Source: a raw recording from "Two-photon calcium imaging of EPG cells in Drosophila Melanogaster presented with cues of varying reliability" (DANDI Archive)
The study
EPG neurons are head-direction cells of the Drosophila central complex; their axons tile the protocerebral bridge, each half of which maps the full circle of directions. Head-fixed flies walk on an air-supported ball with a bright stripe and/or wind as direction cues. The study asks how cue reliability shapes the head-direction signal and how cues are combined and learned.

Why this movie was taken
It is one of many recordings, not chosen for what it shows. Adult female fly 41 (60D05/GCaMP7f), stripe only, closed loop (the stripe moves with the fly's turns), before a block pairing stripe and wind. The bridge runs across the frame; GCaMP7f brightens with calcium. Top: fluorescence, mean of 12 planes (no depth information). Bottom: rise above each pixel's 20th percentile in this clip, more smoothed; residual brain movement can show. 0 to 59.49 s, 183 frames, about 0.33 s each (3 volumes averaged). Rigid motion correction, fixed contrast; no bleaching correction; scale not recorded; view may be rotated or mirrored. Cumulative heading: 0° at 0 s, 538° at 15 s, 868° at 30 s, 1398° at 45 s, 1683° at 58.5 s; almost no turning about 19.5-22.5, 27-30 and 51-57 s.

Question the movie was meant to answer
Where in the bridge is EPG activity, and how, if at all, does it change as the fly turns or stops?

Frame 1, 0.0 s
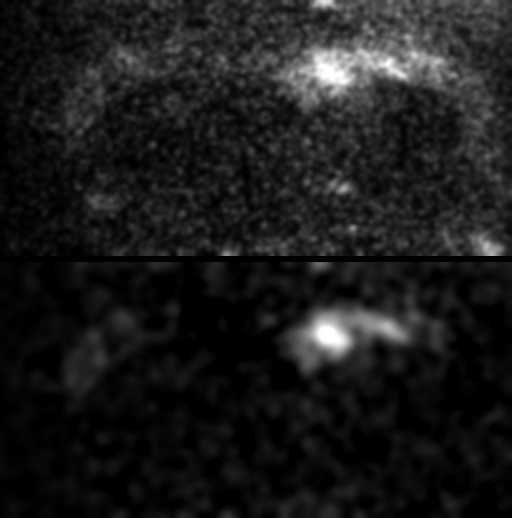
EPG neurons form a ring network that acts as the fly's compass. Each receives input in one wedge of the ellipsoid body and sends an axon to one glomerulus of the protocerebral bridge, the arched neuropil seen here. From other work, local excitation and broad inhibition confine activity to one bump on the ring. That bump appears once in each half of the bridge, because each half maps the full circle. Turning signals, through partner neurons such as PENs, shift the bump, while visual input carried by ring neurons anchors it to landmarks. Here the stripe moves with the fly's turns, so the recording probes whether the bump tracks heading during turns and persists when turning stops.

At the start, EPG calcium is already concentrated rather than spread along the bridge. GCaMP7f is brightest in one half, just beside the midline, with a weaker extension laterally along the same half. A much fainter rise lies near the outer end of the other half, about where the paired copy should be if both halves encode the same direction. Its weakness could reflect uneven expression, depth or tilt rather than less activity. One frame gives a position in the bridge, but cannot show whether that position follows heading.

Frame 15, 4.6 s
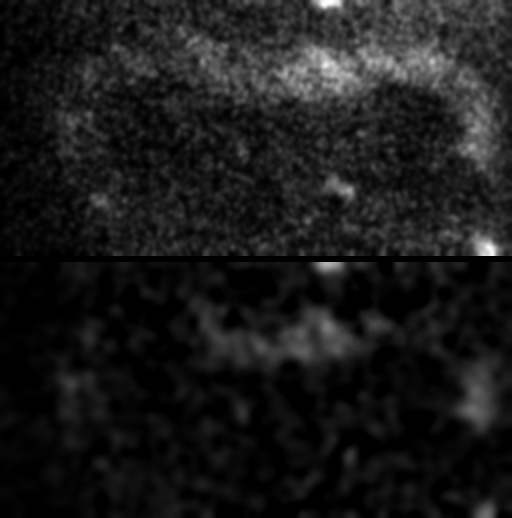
The EPG bump is losing its sharp peak and is probably starting to wrap around the end of its map. GCaMP7f beside the midline falls by about a third by 1.6 s, then more slowly with a small rebound near 3.9 s, and spreads across the midline into the inner glomeruli of the other half. From about 2 s, activity also builds at the outer end of the originally brighter half, reaching its strongest by 4.2-4.6 s.

Because each half maps the full circle, a bump leaving the inner end of one half should re-enter at that half's outer end, while its copy re-enters at the inner end of the other half. Both new sites fit this, so PEN input driven by turning is probably shifting the bump. The fly turns about 65° by 4.5 s, and the bump's mean position around the map moves roughly 90°, so it follows heading within about one glomerulus (45°). Slow calcium decay and averaging across volumes may leave old and new positions overlapping. Bleaching alone cannot explain the gain at the outer end.

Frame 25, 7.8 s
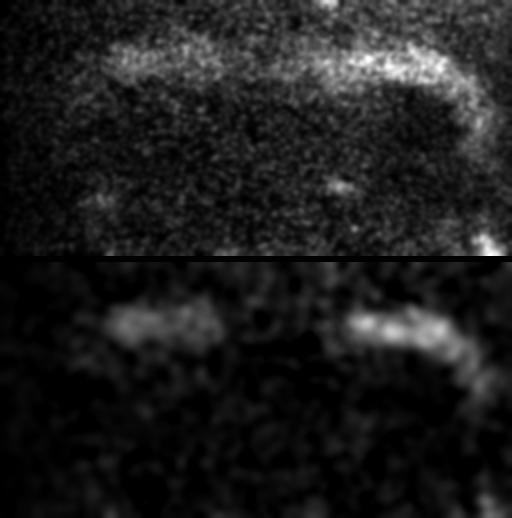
The EPG bump completes its wrap by falling behind the fly's heading and then jumping to catch up. Heading goes from 64° at 4.5 s to 209° at 7.5 s, yet until 7.2 s the bump only creeps: GCaMP7f at the midline fades and recentres on the other half's inner glomeruli, while the outer end of the brighter half stays active. By then the bump lags about 80° behind its starting relation to heading. Within about 0.6 s both sites give way to two brighter bumps, one in the middle of the brighter half reaching toward its outer end, the other in the inner-to-middle part of the opposite half, and the lag is gone.

Both copies moved the same way along the bridge, outer to inner in one half and inner to outer in the other, as expected if both map one ring. The bend of the brighter half lights up on the way, so this was a rapid forward sweep. Steady turning through PENs should move the bump smoothly, so the sudden catch-up suggests that the stripe reset it, or that a weak bump briefly resisted the drive. A fast turn hidden between the 1.5 s heading samples remains possible. The middle glomeruli may simply be better sampled, which would explain much of the brightening.

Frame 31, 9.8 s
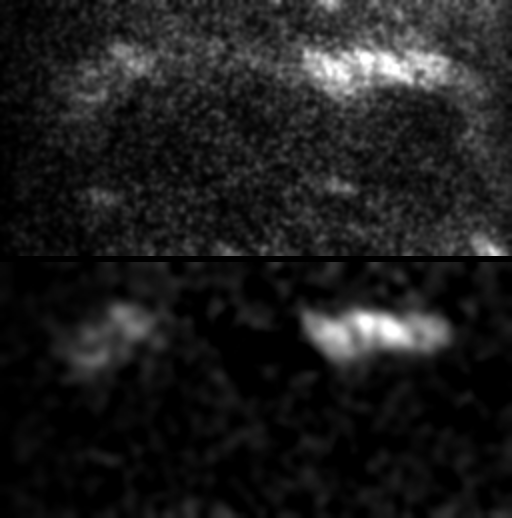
The EPG bump keeps travelling around its map, more slowly than in the jump just before 7.8 s. In the brighter half, activity leaves the outer glomeruli almost at once, by 8.2 s, and lingers in the middle with little net movement until about 9.2 s. It then extends inward, so by 9.8 s it reaches close to the midline. The copy in the other half loses its inner part and slides toward its outer end.

The two halves are again moving in the same direction along the bridge, which supports one ring state read out twice. Since the start, the bump in the brighter half has gone from inner end to outer end and most of the way back inward, about 315° around the map. The fly has turned about 300° by now, so the bump has regained its starting relation to heading, with PEN input probably driving the shift.

The main bump brightens by about a third while its copy stays weak, so the amplitudes are not matched; uneven expression or imaging depth probably contributes.

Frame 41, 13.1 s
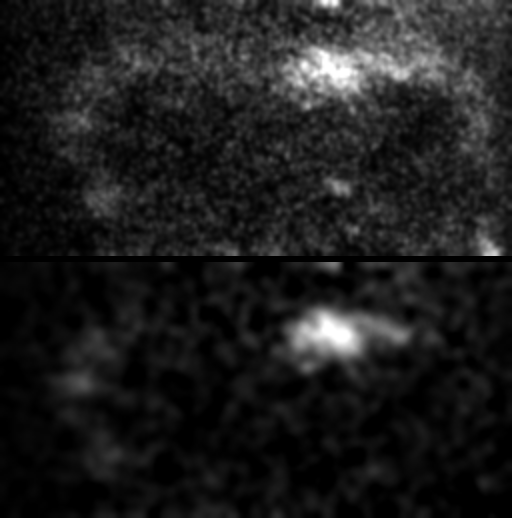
The EPG bump lags as it lingers at the inner end of the brighter half, close to where the movie began. By 10.5 s its peak has shifted to the inner glomeruli beside the midline. It then creeps only slightly further inward, and a weaker lateral tail returns near 11.8 s and shrinks by 13.1 s. The faint copy in the other half slides around the bend toward its outer end, the same direction along the bridge and again the pairing seen at the start.

This recurrence supports a closed ring, but the bump is not keeping up. Between 10.5 and 13.1 s the fly turns about 105°, at a steady 40° per second, while the bump advances only about 50°. It therefore ends about 65° behind its earlier relation to heading. PENs should still be driven by such a turn, so either their push is too weak here or something holds the bump back. One guess is that the stripe gives a poor cue at these headings. The lingering tail could be slow GCaMP7f decay, but decay cannot hold the peak in place for two seconds.

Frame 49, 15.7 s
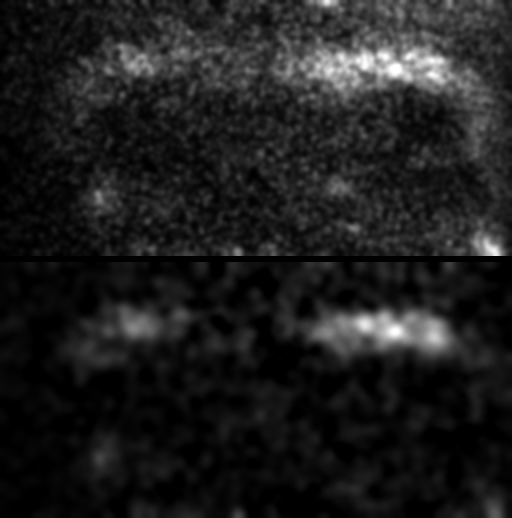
The EPG bump falls further behind heading, then relocates abruptly to the middle of each half. From 13.4 to 15.0 s GCaMP7f beside the midline frays while a weak patch grows at the outer end of the brighter half, and faint activity appears in the opposite inner glomeruli. These are the signs of a wrap starting late: the fly has kept turning at 40-50° per second, and by 15.0 s the bump lags about 100°. At 15.4 s activity is spread over most of the brighter half, and at 15.7 s one broad, brighter bump spans the middle, with its copy in the middle of the other half.

The move takes under 0.7 s, and the frames do not settle its direction. The outer patch suggests a forward wrap of about 200°. But that patch and the opposite inner glomeruli fade as activity spreads laterally from the inner ones, which looks more like a backward step of about 155°. Either way the bump lands near, and somewhat ahead of, the position its earlier relation to heading predicts. A reset by the stripe is the likeliest cause, since turning is no faster than during earlier smooth movement; the stripe's action is inferred.

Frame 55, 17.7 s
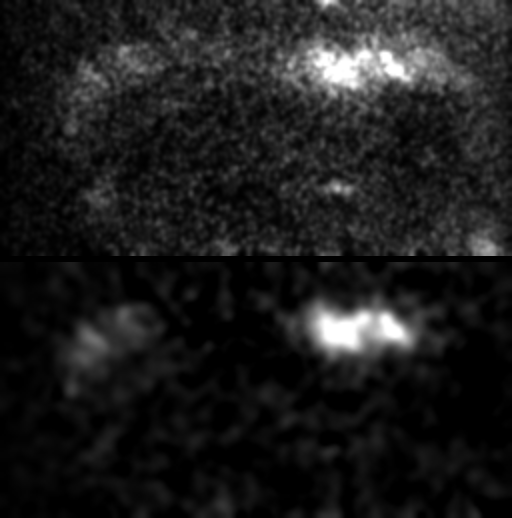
The EPG bump stays in place for about a second while the fly keeps turning, then rotates again in the usual sense as it becomes stronger and more compact. Until 16.7 s it stays broad across the middle of the brighter half, shifting no more than frame-to-frame flicker, although heading advances about 55°. The bump had landed ahead of its earlier relation to heading, so this pause lets the fly catch up. At 17.0 s GCaMP7f brightens on the inner side, and by 17.7 s the lateral glomeruli have faded, leaving an intense inner-to-middle bump. The dimmer copy moves from the middle of the other half toward its outer end, so both halves still report one ring state.

The inner gain and outer loss suggest that PEN drive is advancing the bump while inhibition silences the trailing glomeruli. Their fading within about 0.7 s makes slow GCaMP7f decay a poorer explanation for the tail that lasted seconds before 13.1 s. The stripe probably holds the bump until heading matches it, but this is inferred. The main bump brightens as its copy dims, so uneven sampling or expression along the bridge probably matters more than a general change in firing.

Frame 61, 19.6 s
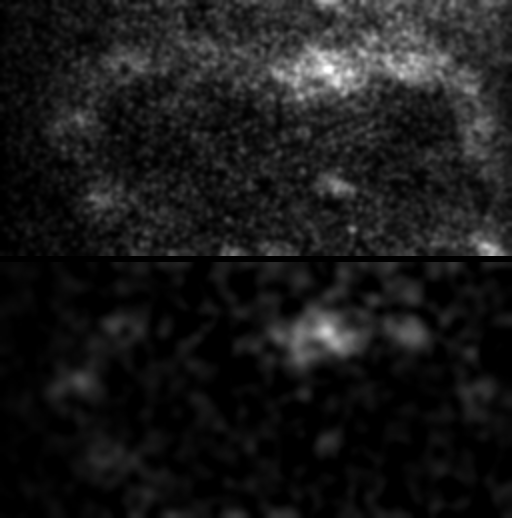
The EPG bump keeps advancing as the fly finishes its turn, then loses amplitude as turning stops. Until 18.6 s GCaMP7f stays strong in the inner-to-middle glomeruli of the brighter half, with some flicker along its lateral tail. From 19.0 s the lateral part fades first, then the peak, which by 19.6 s is about half as bright and centred closer to the midline. The faint copy slips around the bend toward its outer end, so both halves report the same advance. Over these two seconds the bump moves about 55° around the map while the fly turns about 75°, so it follows heading well.

The fade begins shortly before turning nearly stops at about 19.5 s. Declining PEN and locomotor drive would explain the weaker firing, while recurrent excitation keeps a reduced bump in place. The bump also tends to look dimmer close to the midline, so its position may contribute. A fall within about 1 s is too abrupt for bleaching. A faint rise at the brighter half's outer end might be the start of another wrap, but is barely above background.

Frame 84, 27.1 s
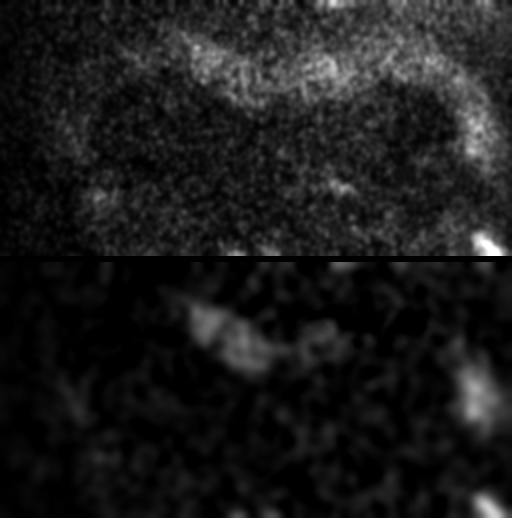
The EPG bump weakens and drifts forward while the fly stands nearly still, then snaps back and wraps with the next turn. Heading stays at 740-742° from 19.5 to 22.5 s, yet GCaMP7f beside the midline fades to a low, ragged band by 22.2 s. By 22.6-23.2 s the outer end of the brighter half and the opposite inner glomeruli outshine it. The weak bump has thus slipped about 60-100° ahead of heading, although its low signal makes the angle rough. At 23.5 s the inner glomeruli rebrighten, and by 24.5 s the bump is back in line with heading.

Slow drift followed by a return is what recurrent excitation with weak anchoring would give: the bump persists but wanders, and the stripe or renewed turning probably pulls it back. Recovery argues against bleaching.

From 25.8 s the outer end strengthens again, and by 27.1 s activity has mostly left the brighter half's inner end for the opposite inner glomeruli. The faint outer copy there has also faded. The fly turns about 120° between 22.5 and 27 s, and the bump ends within 20° of its earlier relation to heading, so this wrap tracks the turn.

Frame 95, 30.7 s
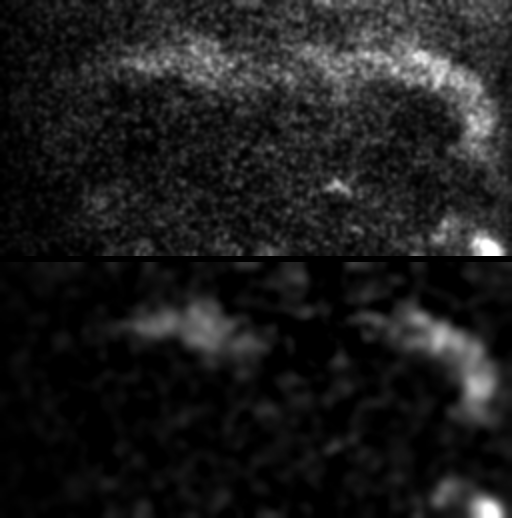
The EPG bump holds its direction through the pause in turning, then moves on as turning resumes. From 27.1 to about 29.4 s, GCaMP7f stays at the outer end of the brighter half and in the opposite inner glomeruli, while the remaining activity near the midline shrinks, leaving a cleaner pair. At 30.1 s the outer bump starts reaching inward. By 30.7 s it stretches into the middle glomeruli, and its copy slides laterally, the same rotation as before.

The stable pair confirms that the split seen at 27.1 s was one direction straddling the ends of the map. Recurrent excitation and the stationary stripe probably hold it, and renewed PEN drive then pushes it on. Unlike the pause near 20 s, the bump neither drifts nor fades, and both copies even brighten slightly, so stopping turns alone need not weaken it. Forward walking, or how well the stripe is seen at this heading, might explain the difference; neither is reported here. The outer glomeruli still glowing at 30.7 s could reflect slow calcium decay or averaging during a fast shift rather than a truly broader bump.

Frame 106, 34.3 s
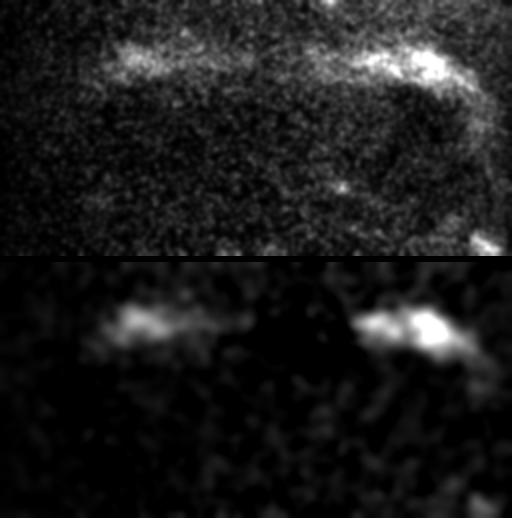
The EPG bump advances, briefly reverses, then advances again, the first clear reversal so far. By 31.4 s GCaMP7f has left the brighter half's outer end for a strong bump in the middle glomeruli. It then weakens and drifts back outward over about 1.3 s, peaking near the outer end again at 32.7 s, while the copy in the other half slips back toward the midline. By 33.0 s both copies have jumped forward again, and by 34.3 s the bump is brighter and more compact, with little outer tail.

The matched shift of about 60° in both halves, following the bridge's bend, argues against brain movement or slow calcium decay, since the vacated outer glomeruli rebrightened. Net heading changes by only about 10° from 31.5 to 33 s. A short counter-turn and return between heading samples, with PEN drive switching sides, would fit. So would a correction without any turn, because the first advance had carried the bump about 40° ahead of heading. Brightening on both advances need not mean more vigorous turning: the middle glomeruli have looked brighter than the outer end each time the bump reached them.

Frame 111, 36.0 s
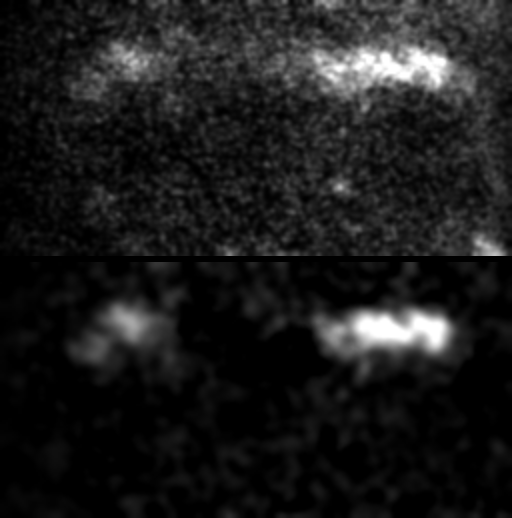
The EPG bump continues its forward rotation after the brief reversal, this time as a gradual advance rather than a jump. Through about 35.3 s the middle glomeruli of the brighter half gain GCaMP7f while the lateral peak persists. By 36.0 s the outer tail has almost gone, and a weaker patch appears closer to the midline. The copy loses its inner tail, then spreads around the bend toward the other half's outer end, so both halves report the same shift.

Within the brighter half, bright lobes stay nearly in place as their relative strengths change. The bump therefore probably advances by recruiting fixed neighbouring glomeruli: PEN drive excites the leading side while inhibition silences the trailing one. The lead outpaces the loss, leaving a broader, flatter bump, though calcium decay and averaging could contribute. The shift is about one glomerulus (roughly 45°) while the fly turns nearly 80°. The bump started slightly ahead of heading and ends slightly behind it, so both the smaller step and the earlier lead stay within about 20° of good tracking.

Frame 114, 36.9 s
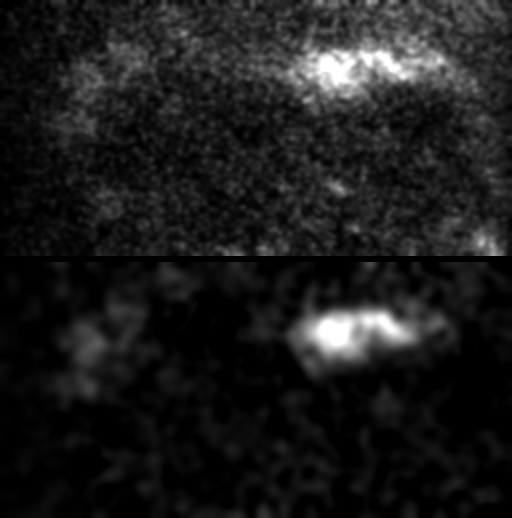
The EPG bump takes another step in the same rotation, mostly in one quick move, then creeps. By 36.3 s the inner glomeruli that were only weakly active at 36.0 s have become one of the brightest sites, while the lateral lobe of the brighter half has collapsed to a faint tail. Over the next 0.6 s the inner lobe becomes dominant, a weak edge spreads toward the midline and the middle lobe dims slightly. The copy moves around the bend toward the other half's outer end, so both halves again agree.

The flat bump at 36.0 s was thus probably a handover in progress: PEN drive had already recruited the leading glomeruli, and inhibition then silenced the trailing ones. Their loss within about a third of a second argues against slow GCaMP7f decay as the main cause of that breadth. The copy dims as it moves while the main bump stays strong, suggesting weaker expression or sampling around the bend rather than less network activity.

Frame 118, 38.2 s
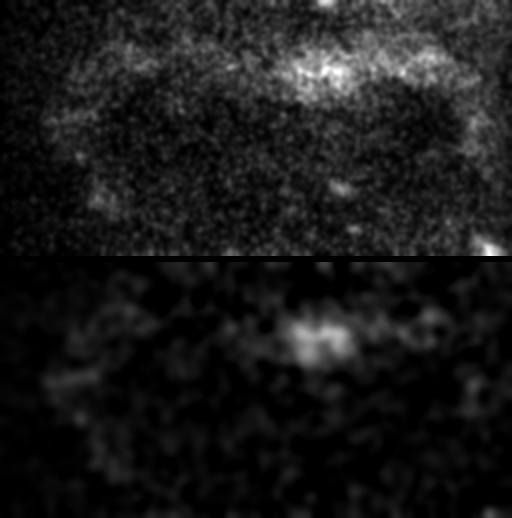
The EPG bump finishes its step toward the midline, then loses amplitude as the fly stops turning. The middle glomeruli of the brighter half give way first, mostly by 37.3 s, while the inner lobe stays intense until 37.6 s. That lobe then dims by almost half, and a neighbouring patch closer to the midline becomes nearly its equal by 38.2 s. The faint copy continues around the bend toward the other half's outer end, so both halves still report the same small advance.

Heading shows another brief pause here: the fly turns only 8° between 37.5 and 39 s, after about 65° per second before it. The trailing glomeruli probably lost PEN drive and were inhibited first, before EPG firing fell more generally. The weakening resembles the one near 19.6 s, at a similar map position and also as turning stopped, so loss of turning or walking drive is a likely cause. The bump also tends to look dimmer close to the midline, so weaker sampling there could contribute. A faint rise around the bend of the brighter half is too weak to call another wrap.

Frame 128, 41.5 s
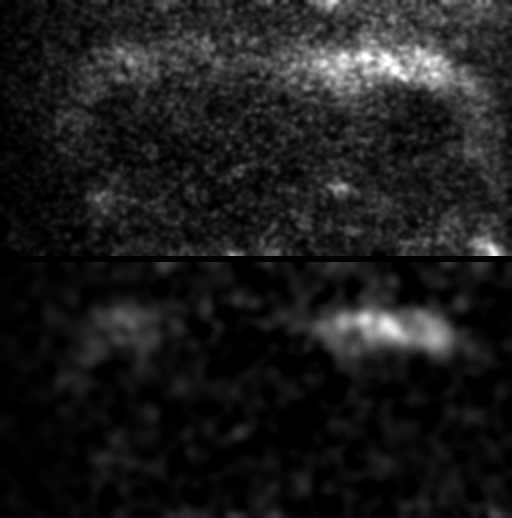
The EPG bump fails to follow a fast turn, then slides backward into the middle of its map, the longest reversal so far. Until 39.9 s GCaMP7f stays dim and recentres slightly closer to the midline, with a faint rise at the brighter half's outer end, as if a wrap were starting. From 40.5 s the bump strengthens and moves outward. By 40.9 s it recruits a lateral lobe, and by 41.5 s it spans the middle glomeruli while the outer-end patch has gone. The copy retreats around the bend, away from the other half's outer end.

The fly, however, turns forward: about 130° between 39 and 40.5 s, and about 30° more by 41.5 s. The bump first stands still, falling over 130° behind, then moves back by more than 100°. A counter-turn is therefore unlikely. Both halves pass through the intermediate glomeruli in backward order, while the sites a forward wrap would use fade, so the reversal is real in the network. Because the lag had become so large, moving back was nearly as short a way around the ring to the correct direction as moving forward. The stripe probably pulled the bump there; cue jumps can reset the bump in other flies (PMC5440168). The stripe's action is not imaged.

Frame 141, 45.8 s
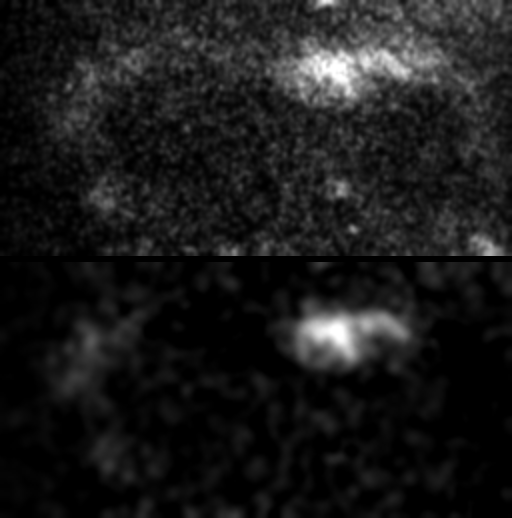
The EPG bump holds in the middle of its map for about two seconds, then resumes its usual rotation. Through 42.8 s GCaMP7f shifts slightly outward in the brighter half as the lateral lobe becomes strongest. By 43.8 s three lobes are nearly equal. The inner lobe leads at 44.5 s, the lateral glomeruli fall almost silent by 45.1 s, and activity settles nearer the midline by 45.8 s. The copy slides around the bend toward the other half's outer end and dims. PEN drive probably recruits the leading glomeruli while inhibition silences the trailing ones.

The fly keeps turning at about 30° per second during the hold. This ends the correction that began with the backward slide: by 43 s the bump is within 10° of its earlier relation to heading, and from 43.8 to 45.8 s both advance by nearly 70°. A bump just short of the midline also fits 1398° at 45 s, slightly under four turns, provided whole laps are ignored. The bump lost a lap near 41 s by going back the short way, yet it now points in the right direction. This suggests a compass that is corrected to an absolute direction rather than one that counts turns; the stripe is the likely reference.

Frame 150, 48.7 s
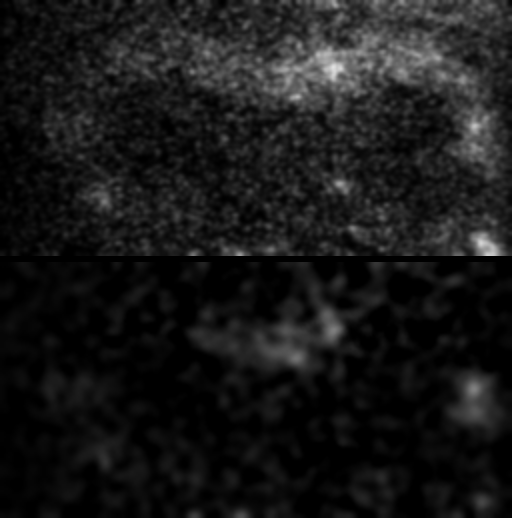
The EPG bump moves along the inner end of its map and wraps around again, keeping pace with the fly's steady turn. Until 47.1 s GCaMP7f stays concentrated just short of the midline, with its lateral tail shrinking and the peak flickering. The peak then dims and, by 48.4 s, has broadened while a patch appears at the outer end of the brighter half. By 48.7 s that patch strengthens, and the remaining inner activity reaches across the midline into the opposite inner glomeruli as the other half's faint outer copy fades.

This matched handover probably reflects PEN drive carrying the bump through the ring's closure; the outer gain is not expected from bleaching or calcium decay. From 45.8 to 48.7 s the bump advances about 90° and heading about 90°, so at 30° per second the closure is crossed without the lag seen near 7, 15 and 40 s, when the fly turned faster. The split resembles the one held from 27 to 30 s but is not yet as far along. Dimming has accompanied several wraps, so map-dependent expression or sampling probably contributes alongside weaker firing.

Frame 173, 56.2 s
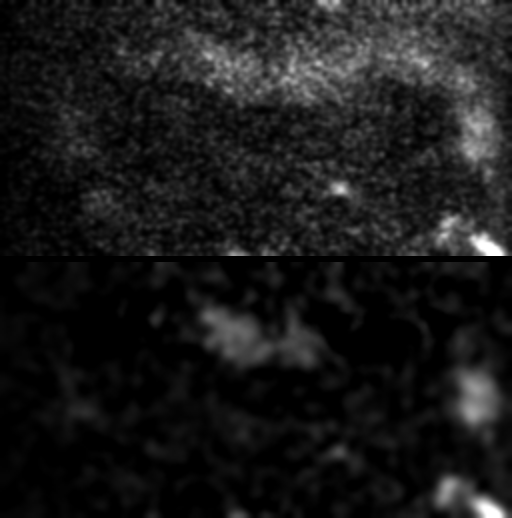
The EPG bump completes its wrap and then holds its direction through the pause in turning. At 50.0 s GCaMP7f still straddles the midline; by 51.3 s it has cleared the brighter half's innermost glomeruli, settling in the opposite inner glomeruli and at the brighter half's outer end. This pair stays in place through 54.9 s with only mild dimming, then spreads slightly back toward the midline by 56.2 s, too little to call a shift.

PEN drive probably carried the bump past the ring's closure and then balanced as turning stopped, leaving recurrent excitation and the stationary stripe to hold it. Heading rises about 45° from 48.7 to 51 s and then stays at 1558°, and the bump follows both the advance and the stop to within about 15°. The bump sits within about 10° of where it was held from 27 to 30 s, although the fly's heading, ignoring laps, is now about 55° short of that reached before the first pause ended a lap of similar position; the two held headings themselves differ by about 30°. The offset between bump and heading has therefore shifted by only about 20-25°. Brightening beyond the outer end lies outside the main arch and may reflect tissue movement.

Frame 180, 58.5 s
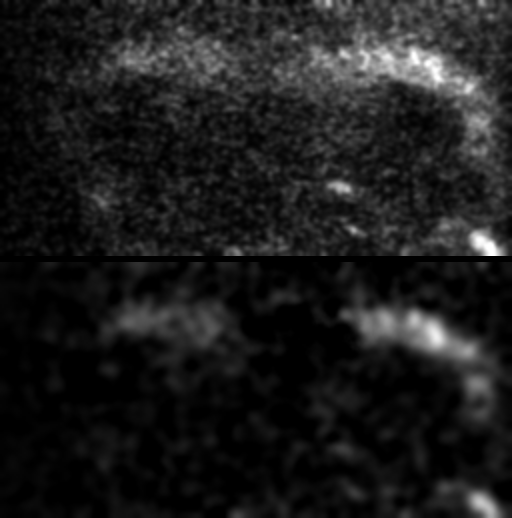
The EPG bump moves on in its usual rotation as the fly makes a fast turn, first lagging and then catching up. Through 57.5 s the pair stays at the brighter half's outer end and in the opposite inner glomeruli, with activity near the midline growing to 57.2 s and then thinning. From 57.9 s GCaMP7f begins to reach around the bend. The largest step comes between 58.2 and 58.5 s, when the middle glomeruli brighten sharply and the outer end falls to a remnant. The copy slides laterally in the other half, so both report the same shift.

The fly turns about 130° between 57 and 58.5 s, and the bump advances about 110° between 57.2 and 58.5 s, most of it in the last 0.6 s. It falls up to about 50° behind on the way, then recovers half of that. Renewed PEN drive probably recruits the leading glomeruli, and inhibition, blurred by calcium decay, is clearing the trailing ones. Part of the lag could be calcium kinetics and averaging over each frame. The brightening accompanies movement, but the middle glomeruli have looked brighter than the outer end each time the bump reached them.

